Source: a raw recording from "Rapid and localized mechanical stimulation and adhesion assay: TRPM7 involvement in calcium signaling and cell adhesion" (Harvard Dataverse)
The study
The authors built a device that briefly vibrates a soft gel beside a cell, and filmed calcium in human umbilical vein endothelial cells (HUVECs). One series varies the gel coating; another compares TRPM7 siRNA with non-targeting siRNA.

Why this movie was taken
It is one of many recordings in the coating series (dish 1, cell 2), made to compare calcium across coatings. The 20 kPa polyacrylamide gel has 5% of the normal fibronectin and no crosslinker ("Low Fn"); no siRNA. Left: DIC. Right: same field, YPet/ECFP ratio of the Cameleon sensor (higher = more calcium), log scale from blue (1.5 or less) through cyan, green and yellow to red (5 or more). Brightness follows sensor fluorescence; colour in dim areas is unreliable, and YPet saturation lowers the ratio in the brightest pixels. Widefield, 40x, 37 C; pixel about 0.4 µm (inferred). 30 unevenly spaced frames over 551 s: frames 1-5 every 30 s (0-120 s), frames 6-24 about every 6-10 s (199-371 s), then every 30 s. Between frames 5 and 6 imaging paused while a glass probe was set on the gel about 6 µm from a cell edge, vibrated (about 207 Hz) and lifted. The vibration is not filmed, and the probe's position is not logged. No bleach or drift correction.

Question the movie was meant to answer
Does the calcium ratio differ before and after the vibration on this coating, and if so when and where?

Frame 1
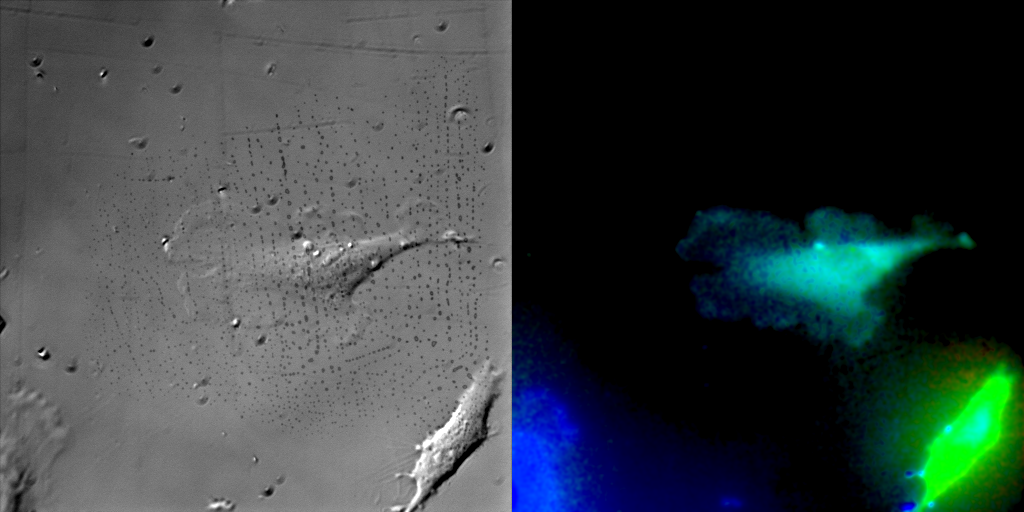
The system is a few isolated endothelial cells gripping a soft gel through integrins. Endothelial cells normally keep cytosolic calcium near 100 nM, with pumps exporting it or loading it into the ER, so opening plasma-membrane channels or ER IP3 receptors raises it quickly. Calcium binding folds Cameleon and increases FRET, raising the YPet/ECFP ratio. The experiment asks whether shaking the gel pulls on the adhesions enough to admit calcium. TRPM7 is the channel candidate tested elsewhere in the study. Here sparse, uncrosslinked fibronectin probably gives the integrins a weak hold, which could blunt force transmission.

Before stimulation, the central cell is polarized, with a broad, thin, lobed lamella on one side of a thicker body and a narrow tail opposite, a shape typical of migrating cells. Its body has a fairly uniform, low ratio of roughly 2, consistent with resting calcium and no local hotspot; the lamella looks lower still, but it is too thin and dim to trust. The compact, thick spindle cell nearby reads higher, about 2.5-3. It may hold more calcium, though its lower-ratio centre could be YPet saturation. The third cell, at the opposite edge of the field, gives a very low, diffuse ratio that says little about its calcium. One frame cannot show whether these levels are stable.

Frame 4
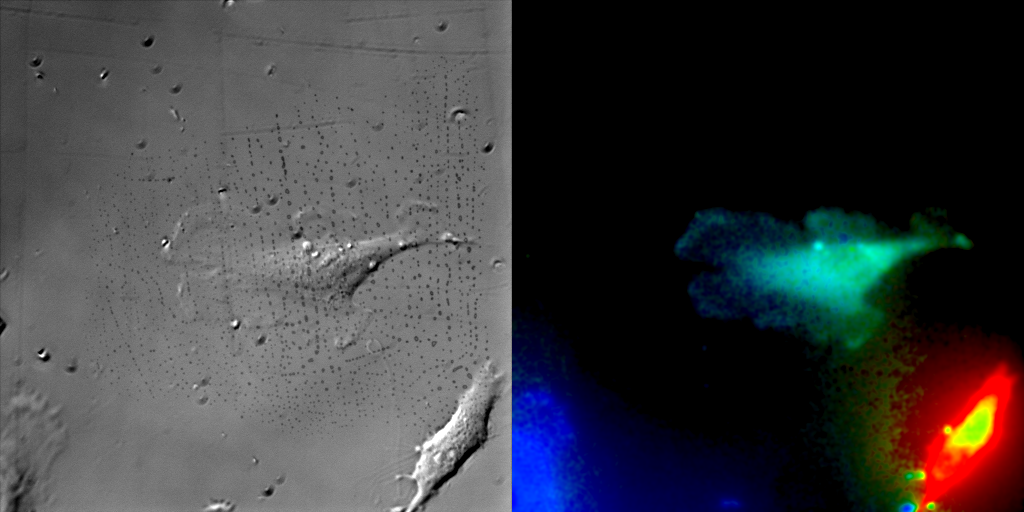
The spindle cell fires a large calcium transient before any vibration. Its ratio barely changes across the first two frames, then jumps from about 2.5-3 to 5 or more nearly everywhere by the third (30 to 60 s on the acquisition schedule). It is still high in the current frame, about 90 s on that schedule. A rise this large and cell-wide probably reflects IP3-receptor release from the ER, perhaps sustained by store-operated entry. Endothelial cells can do this with no mechanical stimulus: in zebrafish vessels, VEGF receptors drive calcium oscillations (PMC4720519). What set it off here is not shown. The lower-ratio centre rose too, which fits YPet saturation there. The centre then slips from about 4.0 to 3.6 and the broad end dips just below the top of the scale, possibly early recovery, while the rim stays off scale. DIC shows no obvious contraction.

The central cell's body stays near 2, so the transient did not spread to this non-contacting neighbour. The slight rise in its nearest lobe is probably the spindle cell's out-of-focus glare. Later transients therefore cannot automatically be credited to vibration.

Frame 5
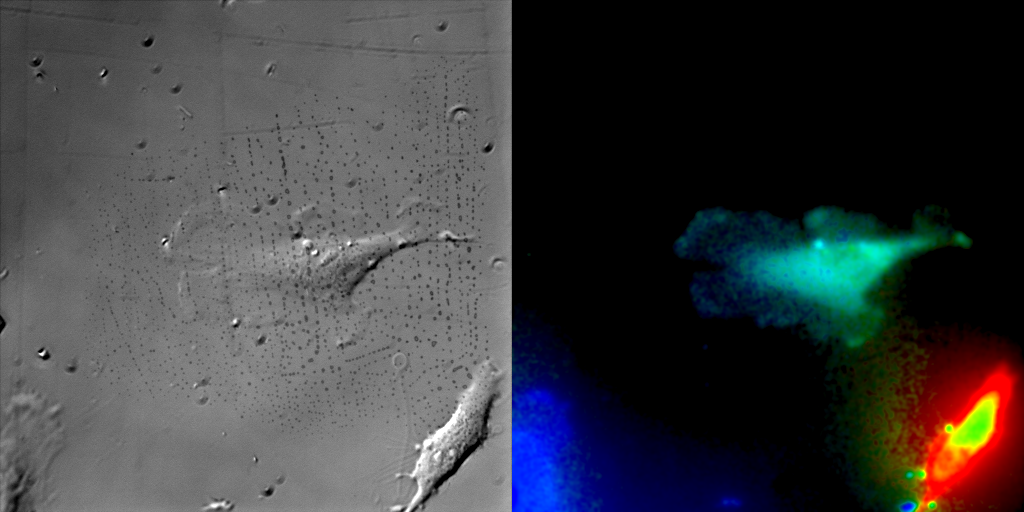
The spindle cell is slowly clearing its spontaneous calcium load, so the slip suspected earlier now looks like real recovery. Its centre falls from just above 3 toward 3, its lower end eases below the top of the scale, and a small round protrusion on its flank drops too. Saturation need not undo this reading: if YPet is clipped in the centre, a lower ratio there means brighter ECFP, hence less FRET and less calcium. Much of the rim stays at 5 or more, where a decline would be hidden. Such a slow fall probably means that pumps returning calcium to the ER and out of the cell only slightly outpace continuing release or store-operated entry.

The central cell holds near 2 with its shape unchanged, giving it a quiet baseline. This is the last frame before vibration (120 s on schedule), so the spindle cell will enter stimulation already elevated, and a later fall in it could simply be this recovery continuing.

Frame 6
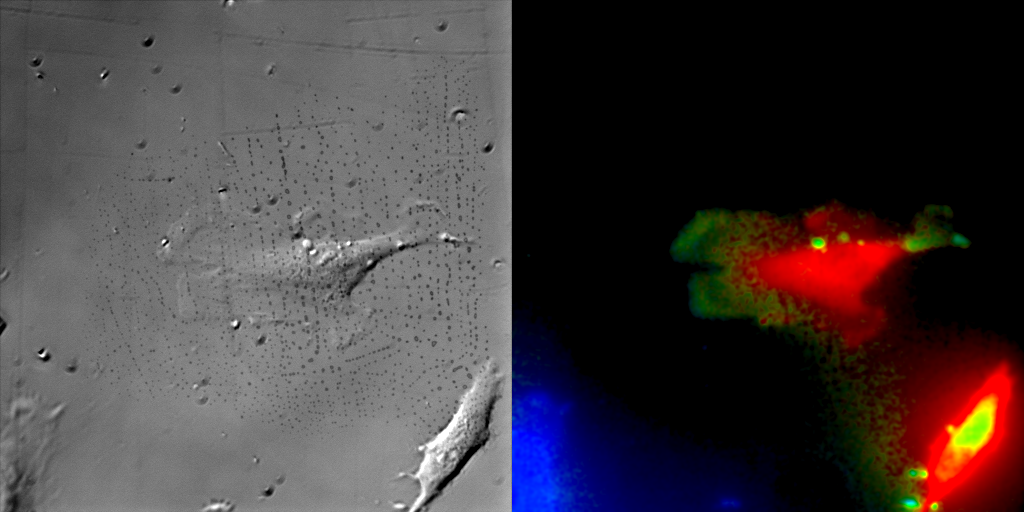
The central cell's calcium has surged during the unfilmed gap. In the first frame after vibration (199 s on the schedule), its body has gone from a steady ratio near 2 to 5 or more, and its side lobes rise too. The front lamella and the tail's neck read lower, around 3-3.5, and the bead-like tail tip stays near its earlier 2.4. These parts are thin and dim, but each has risen less than the body. The quiet baseline and timing favour a response to vibration. In an earlier study with a similar device, most HUVECs on fully coated gels responded across the whole cell; chelating external calcium abolished most responses, and emptying the ER or blocking phospholipase C left mainly local ones (PMC3203865). Entry through stretch-activated channels, amplified by IP3-driven ER release, is therefore the likeliest reading. If so, sparse fibronectin did not prevent force transmission. A spontaneous transient like the spindle cell's, or a reaction to probe placement, remains possible, and the onset and starting site were missed.

The small rounded spots beside the body were already there in DIC; they now stand out because their ratio rises less than the cytosol's, so they are probably vesicles or debris. The central cell's outline is largely preserved, without gross contraction.

The spindle cell is slightly higher than before the gap, where continued recovery would have left it lower: its broad end climbs from about 4.6 to 4.7 and its centre from 3.25 to 3.35. It has probably received some renewed calcium supply. The third cell's rounded margin has partly drawn in, leaving a narrow spike.

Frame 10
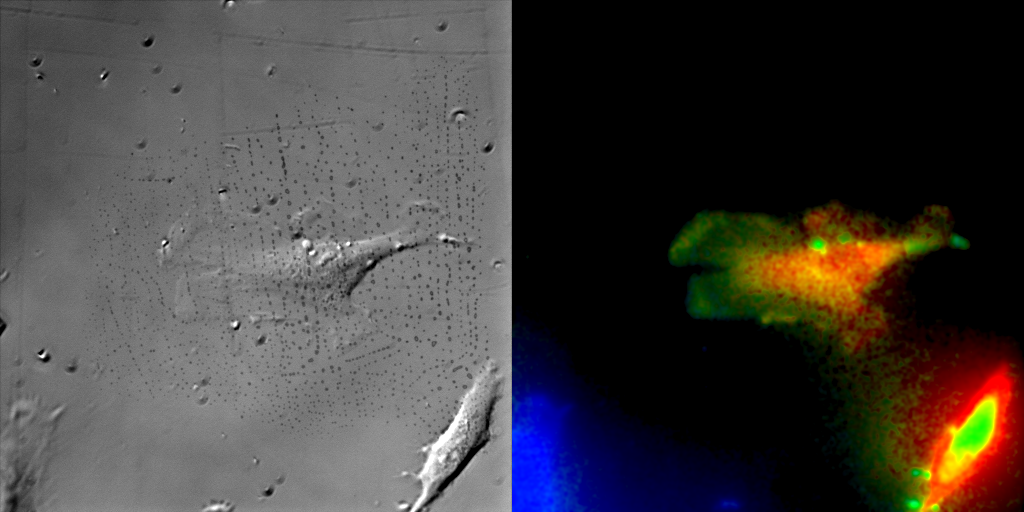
The central cell's calcium is still reaching its thin edges while its body stays off scale, and then the whole cell begins to clear, so the rise behaves like a transient and not a permanent leak. The front lamella climbs from about 3 to 3.6 within 6 s and the lobe by the tail goes from about 3.3 to 5 or more by 12 s, before both fall. That lag suggests calcium rose in the body first and spread outward, though both parts are dim. Over roughly 30 s on the schedule, the body drops from 5 or more to about 4.2, still well above its baseline near 2. Pumps returning calcium to the ER and out of the cell probably now outpace a declining entry or release.

Within the body the fall shows first nearest the lamella, while the part near the tail stays off scale longer. The thinner front may clear faster because it has more membrane per volume; in migrating cells the plasma-membrane calcium pump is also enriched at the front (PMC8158756). Or the front may simply have peaked lower; clipping at 5 hides which. The central cell shows no gross contraction or detachment.

The spindle cell's recovery has resumed. Its centre drops from about 3.3 to 2.9, and most of its rim slips just under the top of the scale.

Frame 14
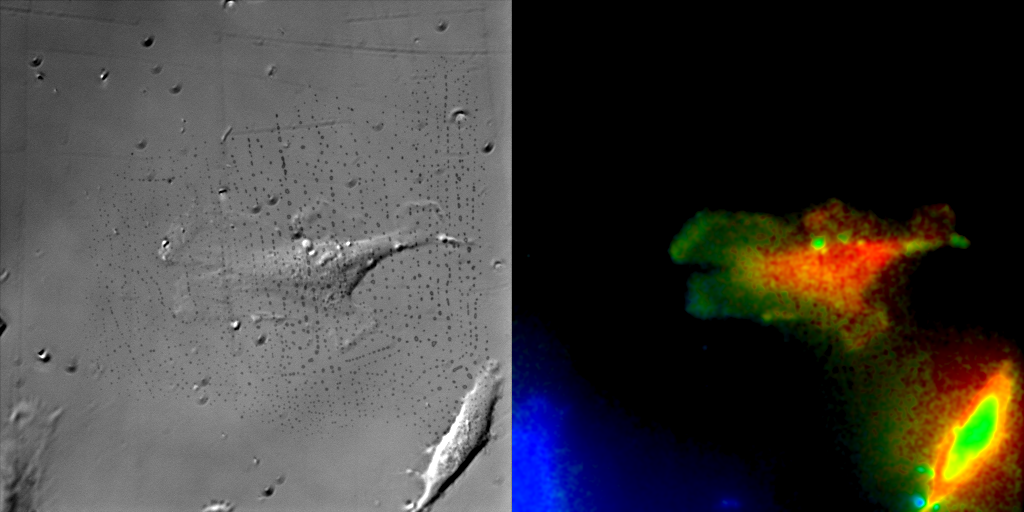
The central cell's recovery has stalled and slightly reversed. Its body climbs over about 30 s from 4.2 to 4.45, reaching about 4.6 near the tail, and then levels off. The rebound is only about 5%, but it builds over three successive frames, so the system has a peak followed by an elevated plateau, perhaps with a weak second rise. Store-operated entry after ER depletion, or a renewed round of IP3-receptor release, could supply calcium as fast as pumps remove it. Lingering entry through stretch-opened channels is also possible, and the ratio cannot separate these. The lobe by the tail rises too, and the bead-like tail tip, which had responded little, goes from about 2.4 to 3, though both readings are noisy. The front lamella ends slightly lower. The central cell's shape is largely unchanged.

The spindle cell keeps clearing calcium: its rim falls from about 4.5 to 4.1, a measurement that does not rest on the saturated centre. At the same time its broad lower flank draws in, narrowing the cell there by about a tenth. Calcium-driven actomyosin contraction on a weakly held flank is one possible cause; ordinary retraction is another. Opposite calcium trends in the two cells argue against a field-wide drift in the sensor signal and fit independent calcium control.

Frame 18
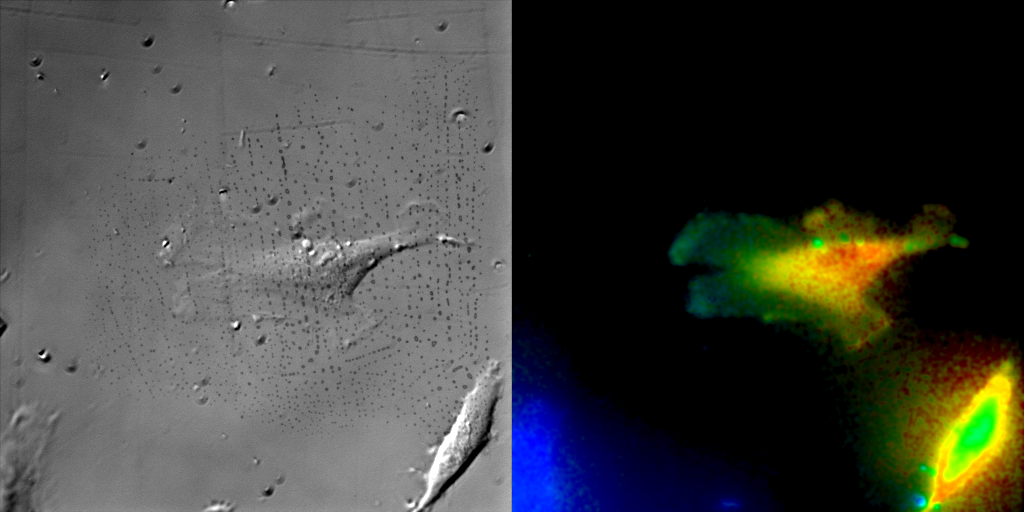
The central cell has left its plateau and is clearing calcium again, so the plateau or weak second rise was short-lived. Its body holds near 4.4 briefly, drops in a clear step, pauses, then falls again. By now it is about 3.8 in the part toward the lamella and a little over 4 near the tail, still well above its baseline near 2. The side lobes fall too. The dim lamella, at about 2.2-2.3, has lost roughly 70% of its rise but remains above its pre-vibration reading. Entry or release has probably weakened enough for ER and plasma-membrane pumps to win. The front leads the recovery again, which fits faster clearance where the cell is thin; a lingering source near the tail would look the same.

The spindle cell continues its slow decline, its rim easing to about 3.8 and its centre slightly lower. Both cells now fall together, but YPet bleaching is unlikely to explain it: quiet cells in sister recordings on this coating hold their ratio within about 2% for minutes, and the central cell's drop is uneven and stepwise. The spindle cell's lower flank has nearly stopped drawing in, and the central cell shows no visible contraction.

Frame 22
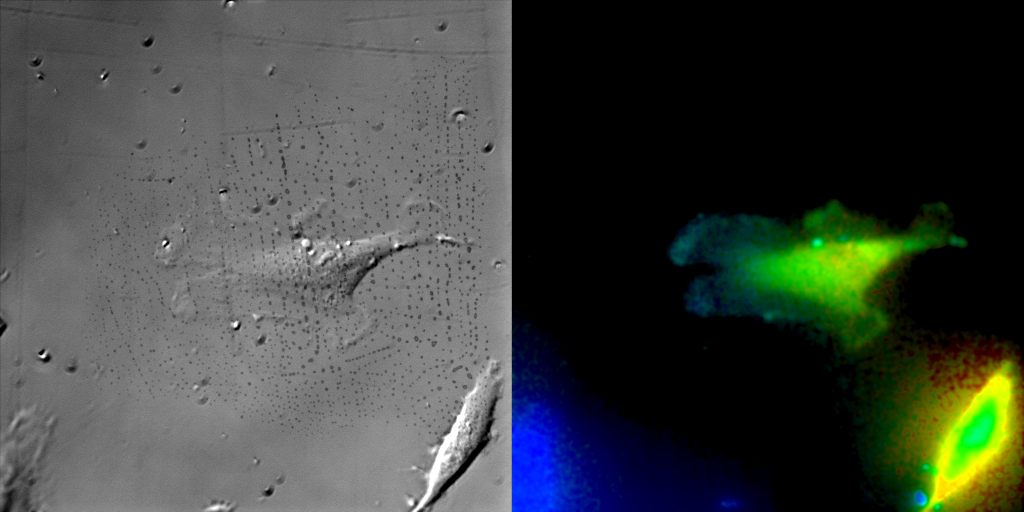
The central cell is now clearing calcium steadily, with no further pause or rebound, so its ER and plasma-membrane pumps probably have a clear lead over whatever entry or release sustained the plateau. Over roughly 30-40 s on the schedule, its body falls frame by frame to about 2.9-3 toward the lamella and about 3.4 near the tail. That is still above its pre-vibration level near 2. The side lobes fall with it, and the dim lamella slips to around 2 or just below.

The front-to-tail difference survives as both ends fall, which fits one cell-wide decline from unequal starting levels; it does not require a source still active near the tail, though a weak one cannot be excluded.

The spindle cell's rim eases only slightly, to about 3.6, and its centre barely moves. This mismatch makes shared YPet bleaching an unlikely main cause of the central cell's drop. Neither cell visibly changes shape, so calcium falls without evident contraction or retraction.

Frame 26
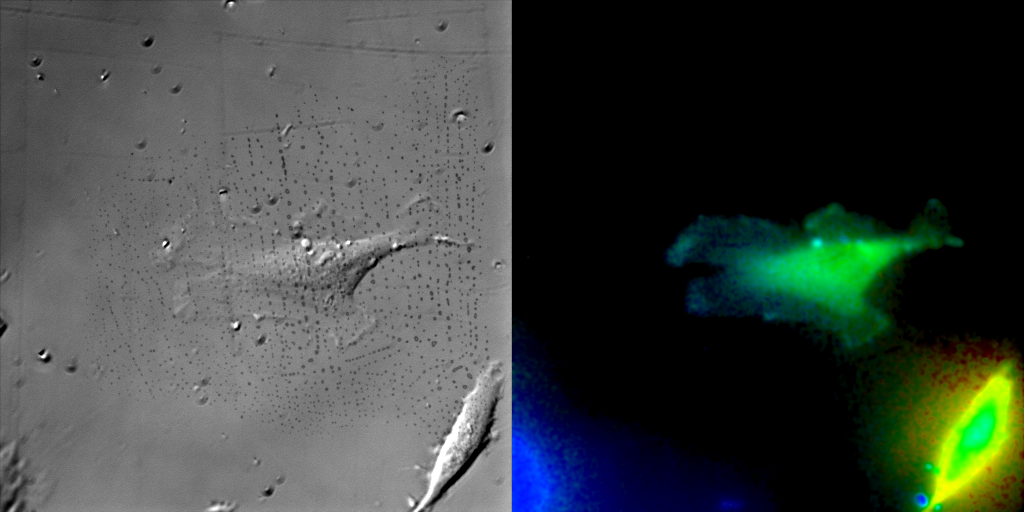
The central cell is now in the later, slower part of its recovery. Its body eases to about 2.4-2.6, still above the original value near 2. This took about 80 s on the schedule, against about 40 s for a comparable proportional drop before. Much of the slowing is expected if pumps clear calcium in proportion to the excess that remains; a residual leak or store-operated entry may add to it. The front-to-tail difference has nearly gone, which argues against a lasting calcium source near the tail.

The central cell keeps its overall form, but its thin lobe by the tail narrows to a point, probably ordinary ruffling at a motile edge.

The spindle cell's rim eases only from about 3.6 to 3.4, while the central cell's body falls by nearly a fifth, so its control remains independent and a shared bleaching artefact looks unlikely.

The third cell draws back sharply toward the field edge in the last 30 s step, after only slight withdrawal earlier in the interval: its DIC margin and diffuse signal both retreat. Retraction or partial detachment is possible, but its poor signal gives no calcium explanation.

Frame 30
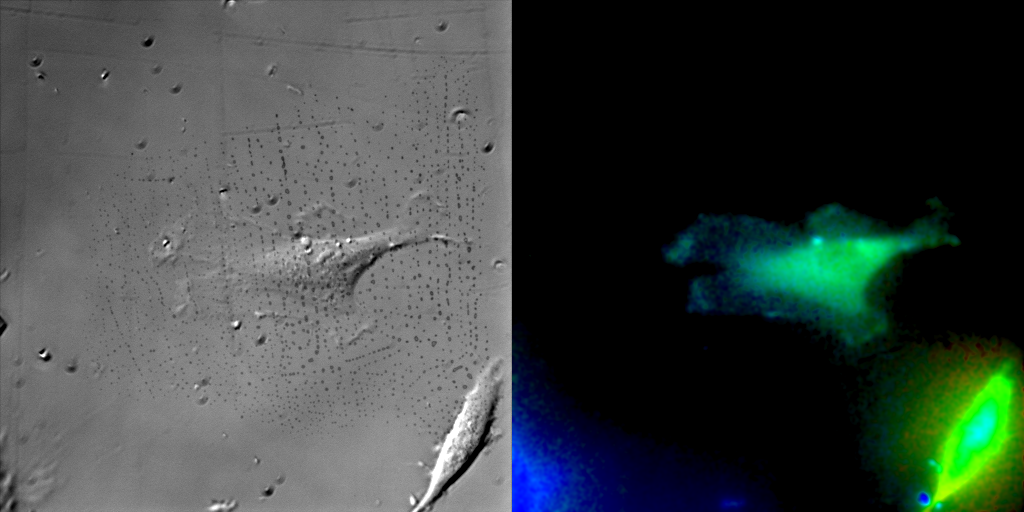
The central cell is close to its resting calcium but not fully there: its body eases only from about 2.5 to 2.3 over two minutes on the schedule, about 10% above its pre-vibration value. The body is now almost uniform, and no new rise appears, so pumping and residual leak are probably near balance.

The spindle cell's decline quickens again, with its rim slipping from about 3.4 to 2.9 and its centre from 2.4 to 2.1, so its earlier slow stretch was a lull in recovery. It drops about 12-14% while the central cell drops about 7%, and quiet cells in sister recordings on this coating show almost no drift, so YPet bleaching is not needed to explain either fall.

The central cell's small lobe by the tail shrinks and dims, probably local membrane withdrawal, while the body stays attached.

Overall, the central cell shows a large, reversible rise across the stimulation gap, probably vibration-induced. The spindle cell's unprompted transient, the unfilmed onset and the lack of a sham-probe control keep the cause from being certain.

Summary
The isolated endothelial cells set cytosolic calcium by balancing entry and ER release against pumps, and Cameleon FRET reports the result. Times here follow the acquisition schedule. The spindle cell fired an unprompted transient between 30 and 60 s, from about 2.5-3 to 5 or more. It was recovering by 120 s, stood slightly higher again at 199 s, then fell slowly, its rim reaching about 2.9 by 551 s. Its lower flank drew in between about 199 and 311 s. The central cell, polarized like a migrating cell, held near 2 until 120 s. By 199 s, after the unfilmed vibration, its body read 5 or more; its thin lamella and tail lobe peaked 6-12 s later. The body fell to about 4.2 by 231 s, rebounded slightly to about 4.45 near 261 s, then declined to about 3 by 351 s and 2.3 by 551 s. Pumps probably overtook a fading release or entry, perhaps store-operated. The central cell kept its overall form while its thin lobes remodelled. The third cell's margin partly drew in across the gap and withdrew sharply between 401 and 431 s, and its signal was too poor to interpret.

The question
The answer is partial. The central cell's ratio clearly differs before and after vibration. Its body is near 2 through frame 5 (label 76 s, schedule 120 s) and at least 5 in frame 6 (label 95 s, schedule 199 s). Later frames (labels 247, 399 and 551 s) show a plateau and near-complete recovery. The rise covers the body, side lobes, lamella and tail lobe, so it is cell-wide, and recovery leads toward the lamella. Onset, starting site and true peak are lost to the gap and clipping. The spindle cell was already elevated; it gained a few percent across the gap, too little to separate a response from its own transient. Its spontaneous transient keeps vibration from being proven as the cause. Sister recordings make it likelier: three other low-fibronectin cells and one on uncoated gel were quiet beforehand and rose only after the gap, though locally, on one side of the cell, while one cell on full fibronectin did not respond. In earlier work on fully coated gels, 80% of HUVEC responses were cell-wide (PMC3203865). These few cells cannot show a coating effect.

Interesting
1. The spindle cell stays elevated for minutes after its spontaneous transient, and its recovery is interrupted across the stimulation gap. Sustained store-operated entry, weak extrusion or a small added response to vibration could explain this. The transient is certain, the mechanism is not. Longer unstimulated recordings with external calcium removed or Orai channels blocked would test it.

2. The central cell's recovery reverses briefly, by about 5%, and stays higher near the tail until late. This could mean a second release or entry phase, with faster clearance in the front, where migrating cells concentrate the plasma-membrane calcium pump (PMC8158756). I am fairly sure of the rebound but unsure of its source. IP3-receptor or Orai block, plus faster imaging with an unsaturated sensor, could separate these.

3. The spindle cell's broad lower flank narrows by about a fifth between 199 and 311 s, while its calcium is high but falling. The third cell's margin also withdraws. Calcium-driven actomyosin contraction, weak adhesion or ordinary motility could contribute. I am confident of the shape changes but not of their cause. Traction-force and adhesion imaging, with sham-probe controls and myosin inhibition, would test this.

